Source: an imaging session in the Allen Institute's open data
# When a mouse sits still, activity shifts from deep to superficial inhibitory cells in its visual cortex

Partway through an hour of training, this mouse lost interest. The same stripes kept flashing, but it now sat still for a minute or more at a time, and the inhibitory neurons of its visual cortex began to take turns. When the animal was roused, a deep group that answers each flash ran high. Within about 20 seconds of its settling, that group sank, and a group near the surface rose in its place. In the topmost layer, often thought of as a target of arousal signals, about six cells in ten were more active after long stillness than shortly after movement.

Two other things stood out. The network beat three times for every flash, the third time with no grating on the screen. And a group holding nearly a quarter of the cells, quiet for most of the task, reached its highest lasting activity when the flashes ended.

## The circuit and the experiment

Cortical inhibitory neurons come in several families. Parvalbumin (PV) cells inhibit the cell bodies of excitatory neurons. Somatostatin (SST) cells inhibit dendrites and other inhibitory cells. VIP cells mainly inhibit SST cells. Layer 1, the top 100 µm or so, has its own residents, including neurogliaform cells, which slowly inhibit the tips of dendrites where feedback from other areas arrives.

In this adult male mouse, all these families carried the fast calcium indicator jGCaMP8s. The recording followed 792 cell bodies in primary visual cortex, in eight planes 400 µm wide and 39 to 315 µm deep, about 9.5 times a second. "Deep" here therefore means roughly the bottom of layer 2/3. "Signal" below is fluorescence as a percentage above a cell's baseline, and differences are in percentage points. Nothing in the recording marks a cell's family, so every such assignment is a guess.

The mouse was at an early stage of learning to detect change. A grating appeared for 250 ms every 750 ms, 4,798 times. On 268 occasions it turned by a right angle, and a prompt lick earned water. On 19 of these the water came free, mostly after the mouse had slackened. Leaving those aside, it caught 74% of changes in the first 21 minutes, while also licking at 18% of unchanged flashes. It then worked in fits, and in the last 22 minutes it caught 4 of 116. It fidgeted on its wheel but never ran.

## 1. Five overlapping groups favour different depths

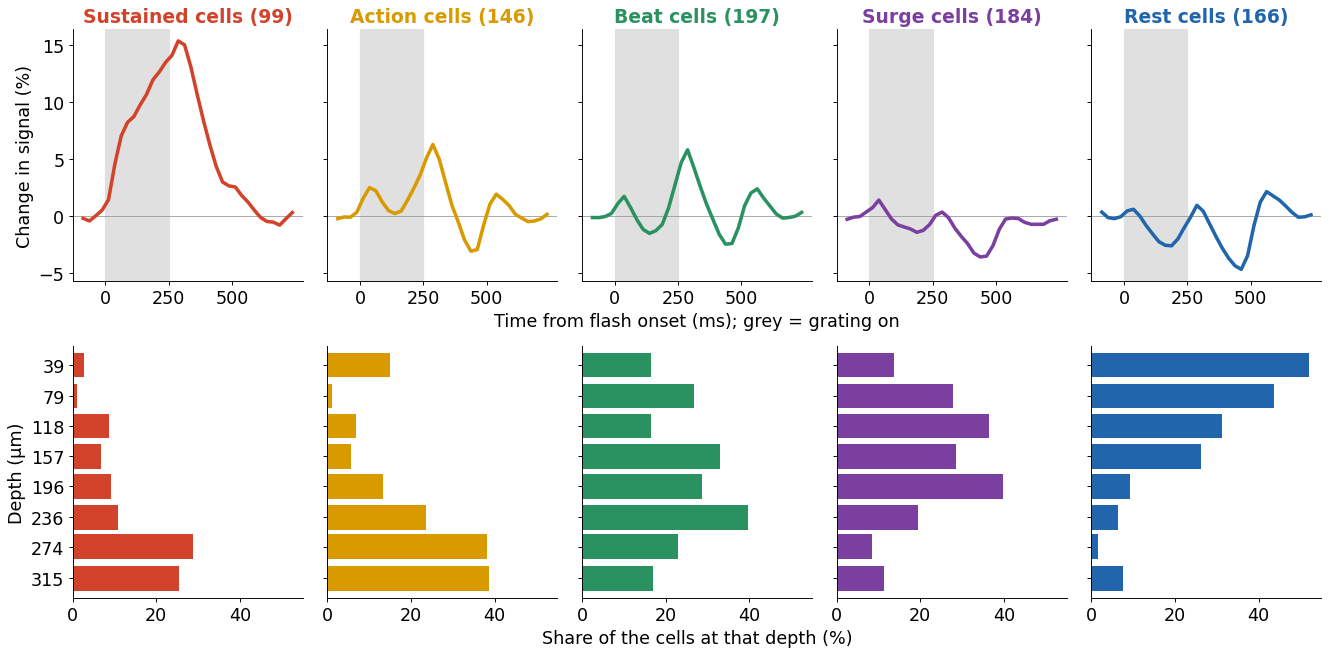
The cells could be sorted into five groups whose members rose and fell together. The names are descriptive.

**Sustained cells** (99) climbed throughout each flash, by about 15 points. Most lay in the two deepest planes.

**Action cells** (146), also deep, rose by 14 points around unrewarded bouts of licking. They were halfway up a quarter of a second before the first lick, about when the body began to move.

**Beat cells** (197) occurred at all depths and pulsed three times per flash.

**Surge cells** (184) favoured the middle depths and were slightly smaller than the others, 10.5 against 11.4 µm across. They did little except during rare, large events.

**Rest cells** (166) dipped during each flash and again just after it, then rebounded in the gap. They made up 52% of the cells at 39 µm and under 5% in the two deepest planes taken together.

The groups blend at their edges, Action and Beat cells most of all, but up to about 80% of cells kept their group between the two halves of the session. Sideways distance hardly mattered. Two cells in one plane had an average correlation of 0.25 when less than 50 µm apart and 0.23 when more than 300 µm apart. At 200 µm or more apart in depth, it fell to 0.15. Near neighbours from different groups (0.19) were much less alike than distant members of one group (0.36).

This is what one would expect if cell type, more than position, decides which inputs a cell follows. Depth and behaviour suggest that Sustained cells are mostly SST cells, Surge cells VIP cells, and Rest cells neurogliaform cells. Beat and Action cells may include many PV cells.

## 2. Superficial cells take over within about 20 seconds of stillness

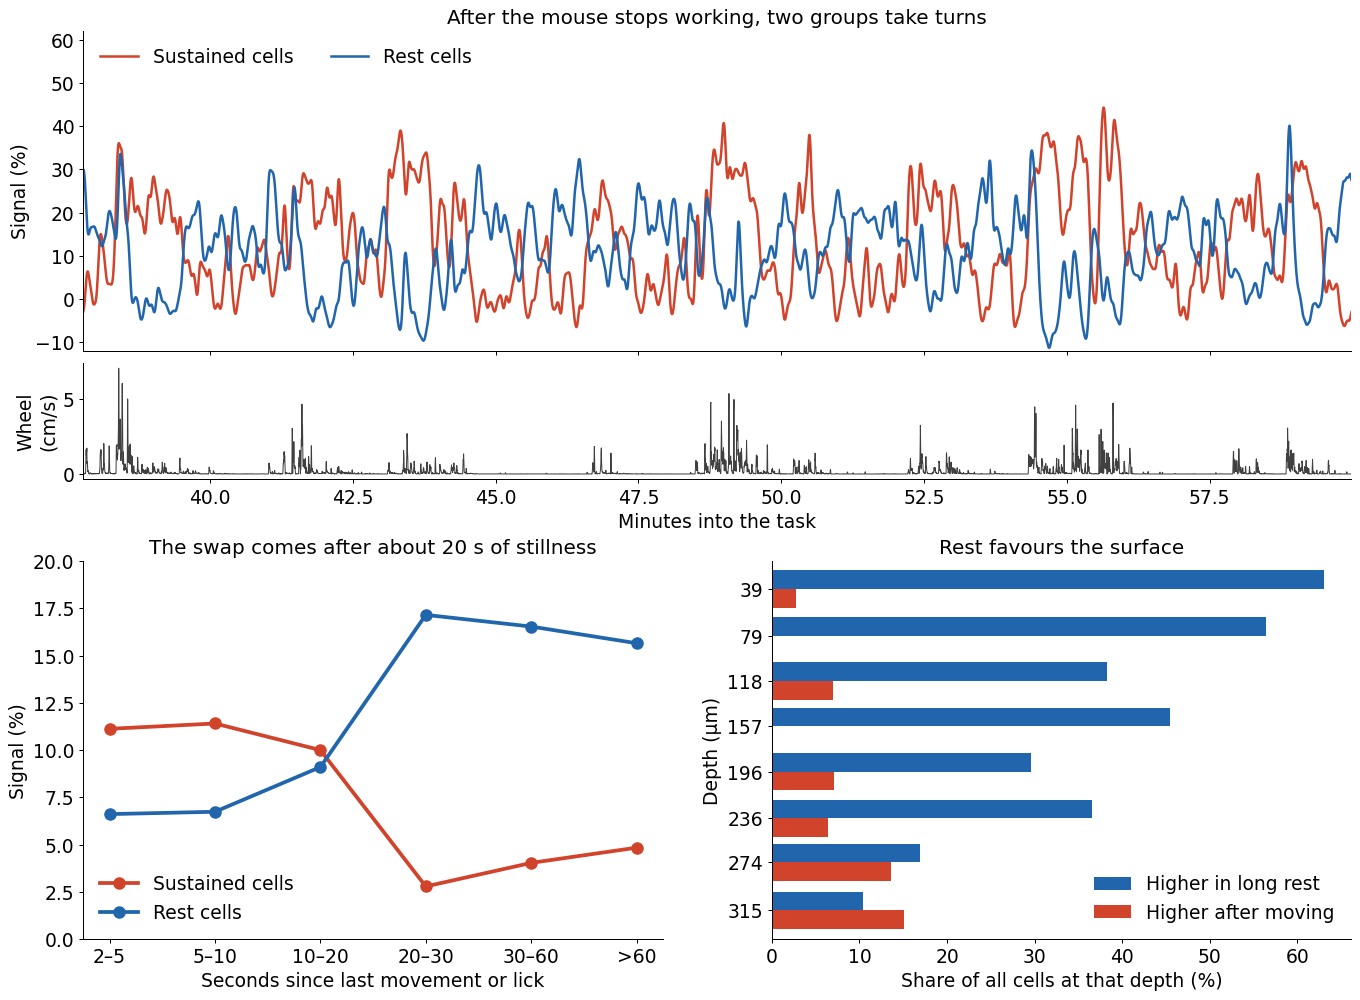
Once the mouse lost interest, it had nine spells of more than 30 seconds without a lick or a clear wheel movement. In these long rests, 35% of all cells were reliably more active than in the pauses 2 to 15 seconds after moving. Only 7% were less active. The share that preferred rest fell from 63% at 39 µm to 10% at 315 µm.

Rest cells went from a signal of 7% to 16%, and most Beat cells rose with them. Sustained cells went from 12% to 4%. It was their standing level that dropped, for their response to each flash barely changed (12 against 11 points). The swap came around 20 seconds after the last clear movement, or 5 to 10 seconds after the last faint twitch, and it did not deepen with longer rest.

Quitting the task did not itself quieten the Sustained cells. They averaged 14% in the last 22 minutes, against 9% during steady work. Their high spells mostly followed rousing, by free water or by one of the surges described below. In pauses more than 45 seconds after either, they were already down at 5%, while Rest cells, at 12%, still had some way to climb.

Over the last 22 minutes the two groups mirrored each other with a correlation of −0.70, even when membership was set by earlier activity alone. The opposition was weaker while the mouse worked (−0.37). A cell's fast behaviour also predicted its slow behaviour. The more the onset of a flash excited it early in the session, the more it later favoured the period after movement over rest (rank correlation 0.47, and at least 0.31 within every plane). Its response to the whole flash was a weaker guide, at about 0.3.

An optical artefact is unlikely. Cells of opposite sign lay tens of micrometres apart in the same plane, and focus drifted by less than 3 µm over the hour. During rest, the uncorrected brightness of Rest cells rose 5% while the surrounding tissue rose 1%. The mirroring does look weaker (−0.29) when the glow that all cells share is left in.

Other work offers two mechanisms. In visual cortex, putative Martinotti cells, the SST cells that send axons to layer 1, are more active during running. One neurogliaform subtype is most active in quiet, synchronised states, although another prefers running. Such differences track the cells' acetylcholine receptors (Bugeon et al., 2022, Nature). In auditory cortex, SST cells strongly inhibit layer 1 interneurons and receive much less inhibition in return (Abs et al., 2018, Neuron). Fading arousal could therefore act on both groups directly, or lower the deep cells and so free the superficial ones. Arousal here is inferred from movement, with no pupil measurement.

## 3. The grating's orientation tips the same balance

The stimulus gives a second test of this opposition, because the computer chose the orientation. About a quarter of all cells (24%) responded differently to the two orientations. Among Sustained cells 59 of 99 did, and they were lopsided: 52 preferred the same one, the gratings at 0° and 180°.

While that orientation was being shown, Sustained cells ran 7.7 points higher and Rest cells 5.4 points lower. The deep Action cells also ran lower, by 3 points. The effect of stillness appeared at nearly the same size under either orientation. Two separate influences thus moved Sustained and Rest cells in opposite directions, as expected if the first inhibit the second. A shared input with opposite effects remains possible.

The population also knew more than the task required. Gratings half a turn apart have the same orientation and presumably differ only in where the bars fall. Yet 36% of cells distinguished 90° from 270°, mostly favouring 90°, and 13% distinguished 0° from 180°. A patch of cortex this small sees little of the screen, so its cells may share a view of the same bright or dark bar.

The most selective individuals were Sustained cells, and they differed in tempo. One at 274 µm reached its full level on the first flash of its preferred grating. Another at 196 µm built from 24% on the first flash to 59% on the tenth, against 5% for the other orientation. Its later flashes added no more than its first. That points to slow clearance of calcium more than to the facilitating synapses known to drive SST cells.

## 4. Each flash sets off three beats

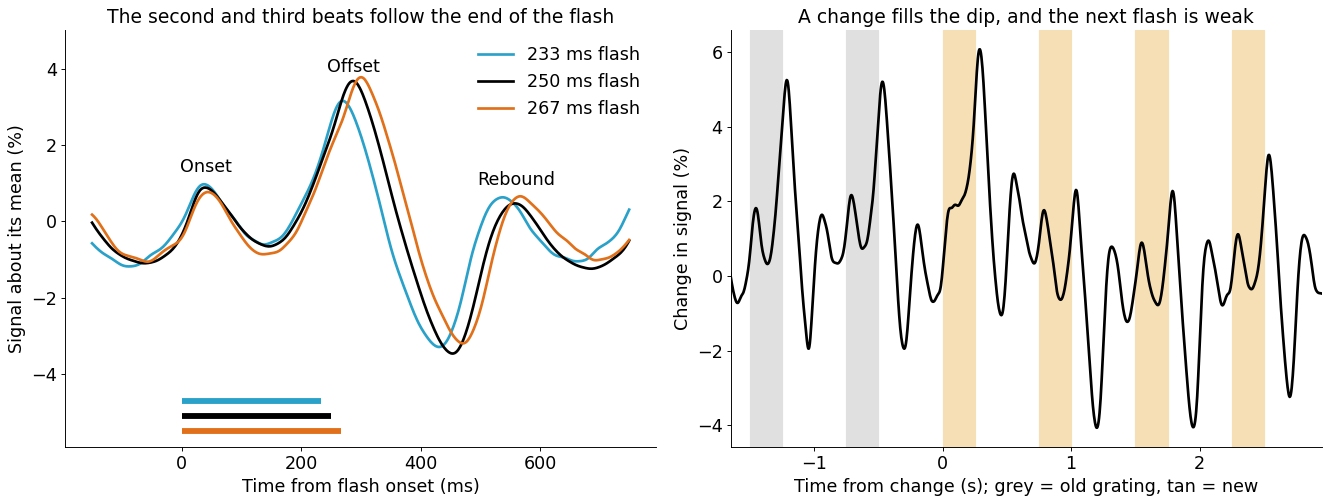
The population peaked about 40, 290 and 560 ms after each flash began, a rhythm close to four beats a second. The first beat was the least widespread, with a reliable rise in 29% of cells. The second involved 70%. Then 96% of cells fell together, and 76% rebounded during the blank screen. Only 16% showed all three rises. The first beat was absent at 39 µm and strongest in the deep planes, whereas the rebound was largest at the top. Even with the surrounding glow subtracted in full, more than half the cells kept the second and third beats.

An accident of the display shows what times them. Some flashes lasted 233 ms and others 267 ms. The longer flash delayed the first beat by only 6 ms, but delayed both the second and the third by 30 ms. So the third beat is an echo of the grating's disappearance, about 300 ms after it. A rhythm running freely from flash onset would not shift in this way, and no train of beats followed the session's last flash. The absolute times may be a few tens of milliseconds too early, which does not affect these shifts.

The echo belonged to stillness. Measured from the trough before it, it was 3.6 points in long rest and 1.1 while the wheel moved. The onset beat changed little. The echo was nearly as large in the still moments of the working period as in long rest, so it does not signal giving up.

Probably each transition on the screen causes a burst, a pause and a rebound in the loop between thalamus and cortex. The second beat starts climbing before the grating ends, so it may be large because the rebound from onset meets the response to offset. Familiar gratings are known to evoke oscillations near 5 Hz in mouse visual cortex (Gao et al., 2021, Journal of Neuroscience). One session cannot show whether training produced this one.

## 5. A change briefly lifts the network, then weakens it for seconds

The right panel above shows 163 changes that drew no lick and no reward. The new grating filled the usual dip between the first two beats, raising the mid-flash response from 0.4 to 2.4 points. This lift was thinly spread, and reliable in only 8% of single cells.

The aftermath reached more cells. On the next flash, the main beat stood 3.0 points below its level before the change, with a reliable drop in 30% of cells and the largest in Beat cells. It was still 2.0 points low two flashes later. The troughs sank too, by 2 points, so most of this was a general lowering and only part a smaller beat.

Simple fatigue predicts that a fresh grating's response declines with repetition. Here the response dropped at once and then recovered over about six seconds as the grating repeated. The drop was 4.2 points after a change to the orientation that Sustained cells preferred, and 1.3 after a change away from it. One guess is that newly driven Sustained cells hold the rest of the network down.

Changes that the mouse caught evoked more early activity than those it missed, 4.9 against 2.6 points. But mistaken licks at unchanged gratings came with the same increment, 2.9 against 0.6, and in both cases the wheel was already stirring. The extra activity therefore probably belongs to the movement that leads up to a lick, and need not mean better seeing. Nor did the cells lose the stimulus when the mouse quit. Their rises and falls at the flash identified the new orientation on all 112 changes it ignored in the last 22 minutes, although their standing levels took one more flash to catch up.

## 6. Rare surges recruit nearly everything, but earned rewards do not

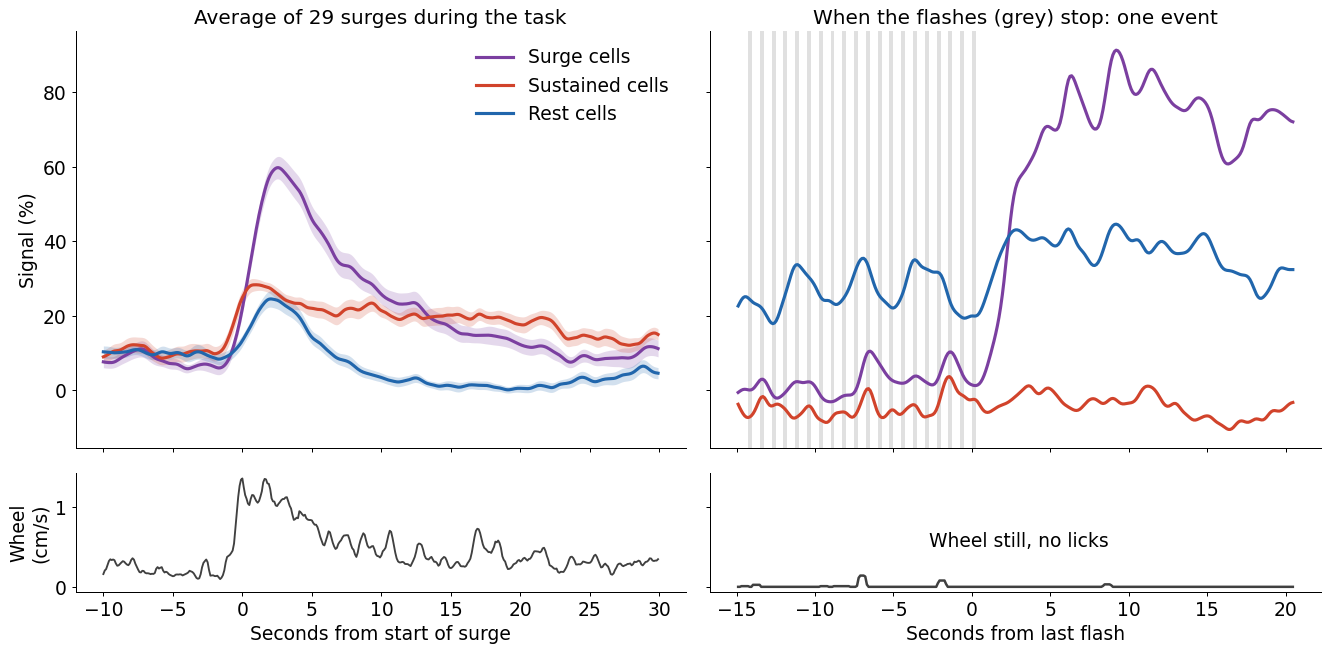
Twenty-nine times in the hour, the whole population surged for about five seconds. In all, 88% of cells rose. Surge cells gained 42 points and the other groups 11 to 23. Twenty-three of these events came after the mouse's first spell of steady work had ended.

Nearly all surges came with wheel movement, but much equally vigorous fidgeting passed without one and left Surge cells at a signal of 7%. The animal's state seemed to matter. At the same wheel speeds, Surge cells averaged 13% while the mouse worked and 39% in the last 22 minutes. Likewise, earned water raised them by only 1 point, but free water by 11. No more than three surges began within a few seconds of a reward. The population still reported orientation during surges, so the eyes were evidently open.

A surge left the slow balance tipped. Between 12 and 25 seconds later, Rest cells were on average 8 points below their earlier level, with a drop after 23 of the 29 events. In the first seconds, however, Rest and Sustained cells rose together. Whatever opposes them can be overridden.

Surges probably mark abrupt rousing, with a wave of acetylcholine or noradrenaline, to which VIP cells are known to be sensitive. Grooming or a change of posture could look the same on the wheel.

## 7. Surge cells climb when the flashes stop

The recording ran for 20 seconds after the last flash. The wheel stayed still and the mouse did not lick. Yet Surge cells climbed by 73 points, reaching half that height in about 2.4 seconds, and stayed up to the end. Their average of 75% exceeded every 15-second stretch of the task, in which the typical value was 6%. Beat cells gained 20 points, Rest cells rose a little from an already high level, and Sustained cells gained only 1. Taken singly, half of the Surge cells and a third of all cells outdid their own best 15 seconds of the task.

The Surge cells' rise was in their cell bodies, whose uncorrected brightness grew by 31% against 6% in the surrounding tissue. Cells that rose most in surges tended to rise most now (rank correlation 0.56).

VIP cells are known to be suppressed by high-contrast gratings (Millman et al., 2020, eLife) and to ramp up when an expected familiar image is withheld (Garrett et al., 2020, eLife). The likeliest reading is that the stream of flashes held these cells down all hour, with gaps of half a second too short for them to escape. Their quietness during the task would then be imposed on them.

This happened once, and surprise without movement could also explain it. One detail argues against the simplest circuit. The Sustained cells were already low and did not fall further when the flashes ended, so a loss of steady inhibition from that group cannot be the whole cause.

## What this adds up to

In this one mouse, inhibition did not simply rise and fall with engagement. Different cells supplied it at different times: deep, orientation-selective cells during flashes and after rousing, superficial cells in the gaps and in long rest, and a mid-depth group in rare surges and once the flashes were over.

If the guessed identities are right, the dendrites of excitatory neurons pass between two kinds of control as a roused animal settles into stillness. They go from SST inhibition that follows the stimulus to the slower inhibition of neurogliaform cells. Testing that would take molecular identification of these same cells, and silencing the deep group to see whether the superficial one rises.

